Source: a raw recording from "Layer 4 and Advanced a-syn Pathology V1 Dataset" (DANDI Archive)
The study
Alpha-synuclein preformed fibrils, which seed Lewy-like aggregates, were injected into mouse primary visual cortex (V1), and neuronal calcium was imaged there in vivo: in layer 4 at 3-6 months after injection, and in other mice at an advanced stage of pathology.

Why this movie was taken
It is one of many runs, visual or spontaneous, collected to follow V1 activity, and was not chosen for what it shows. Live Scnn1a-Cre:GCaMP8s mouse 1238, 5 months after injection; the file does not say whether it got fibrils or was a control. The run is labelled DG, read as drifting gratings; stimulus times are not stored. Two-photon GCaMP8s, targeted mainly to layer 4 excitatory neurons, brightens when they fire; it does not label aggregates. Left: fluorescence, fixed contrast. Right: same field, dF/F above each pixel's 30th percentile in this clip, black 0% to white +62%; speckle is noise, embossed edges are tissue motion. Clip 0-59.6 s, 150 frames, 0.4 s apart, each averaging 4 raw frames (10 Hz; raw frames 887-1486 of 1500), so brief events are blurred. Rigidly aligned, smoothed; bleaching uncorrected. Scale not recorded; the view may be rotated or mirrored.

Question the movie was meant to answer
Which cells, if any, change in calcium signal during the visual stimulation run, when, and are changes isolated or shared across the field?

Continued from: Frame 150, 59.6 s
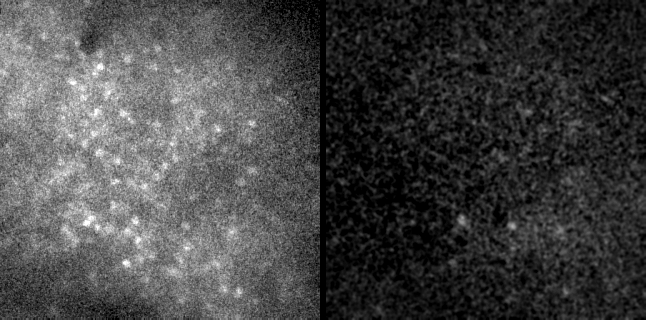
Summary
Layer 4 excitatory neurons in V1 generally receive thalamic input and amplify it through recurrent connections. Spiking admits calcium, which brightens GCaMP8s until the calcium is buffered and extruded. In this movie, firing that stands apart from the background is sparse and passes between neurons. The upper soma is active at 0-4 s and again around 10-17, 20-23, 28-31 and 34-36 s, then sinks below its baseline, probably drifting out of focus. A far-right soma stands out from about 19.2 to 24.4 s, dipping to half near 22 s, a central neuron around 25.6-27.6 s, and a low-field neuron at 30.4-32.8 s. The neuron below the vessel rises within 0.4 s to the top of the display at 43.2 s and holds above its surround until 45.6 s. Other somata follow through 59.6 s. Meanwhile the diffuse signal rises and collapses by up to 10-15%, often within 0.4-0.8 s. Through most of these steps resting somata keep their pattern and change contrast much less than the haze does, which favours neuropil activity over tissue displacement. Displacement is better supported near 4-5, 9-10, 24-26, 42.8, 46.0 and 55.2 s.

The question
The movie answers this partly. Individual neurons do change: the upper soma at 20.4 and 28.4 s, the far-right soma at 19.6-21.6 s, the neuron below the vessel at 43.2-45.6 s and the central soma at 44.8 s are the best supported, because they rise or persist against a dimmer surround. These changes are mostly isolated and staggered, with brief overlaps at 20.4-20.8, 40.4, 55.2-56.0 and 58.8 s. The clearest shared recruitment is at 28.4 s, when at least five scattered somata rise with the diffuse signal. A signal shared across the field also changes. It contains a 4.0 s rhythm of about ±3.5%, some 15% of its variance, strongest in brightly labelled tissue. The same 4.0 s rhythm appears in another grating run from this mouse and in grating runs from two other mice, but not in this mouse's spontaneous run. It is therefore probably locked to the grating cycle. Most of the swings are not: the spontaneous run has swings just as large. Without stimulus times, no single event can be assigned to a grating, and no effect of alpha-synuclein can be inferred.

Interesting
1. The upper soma becomes active repeatedly, while most somata appear once or twice; a soma right of centre also recurs. It could be broadly tuned, unusually excitable, or simply well placed in focus. I am fairly confident of the recurrence, but not of its cause. Aligning its motion-corrected trace to grating direction over many trials would test tuning.

2. Diffuse rises often recruit few distinct somata (39.6, 54.8 s). In layer 2/3 of mouse V1, neuropil responds to gratings more strongly and reliably than nearby somata and fluctuates coherently over at least 200 µm [PMC5519560], which fits this pattern. My confidence in a neural origin is moderate, because blood-related changes in light transmission can also mimic activity in two-photon imaging and respond to gratings [PMC12119086]. A calcium-independent red fluorophore, with stimulus, running and pupil records, would separate these.

3. The low-field cluster stays bright in raw fluorescence with mostly small dF/F, despite brief rises of single members at 2.8, 43.2 and 58.8 s. Strong expression or raised resting calcium could explain this, the latter perhaps reflecting cell stress. The pattern is moderately certain, its cause unknown. Lifetime imaging of a suitable calcium sensor, then registered staining for phosphorylated alpha-synuclein and expression level, would test it.

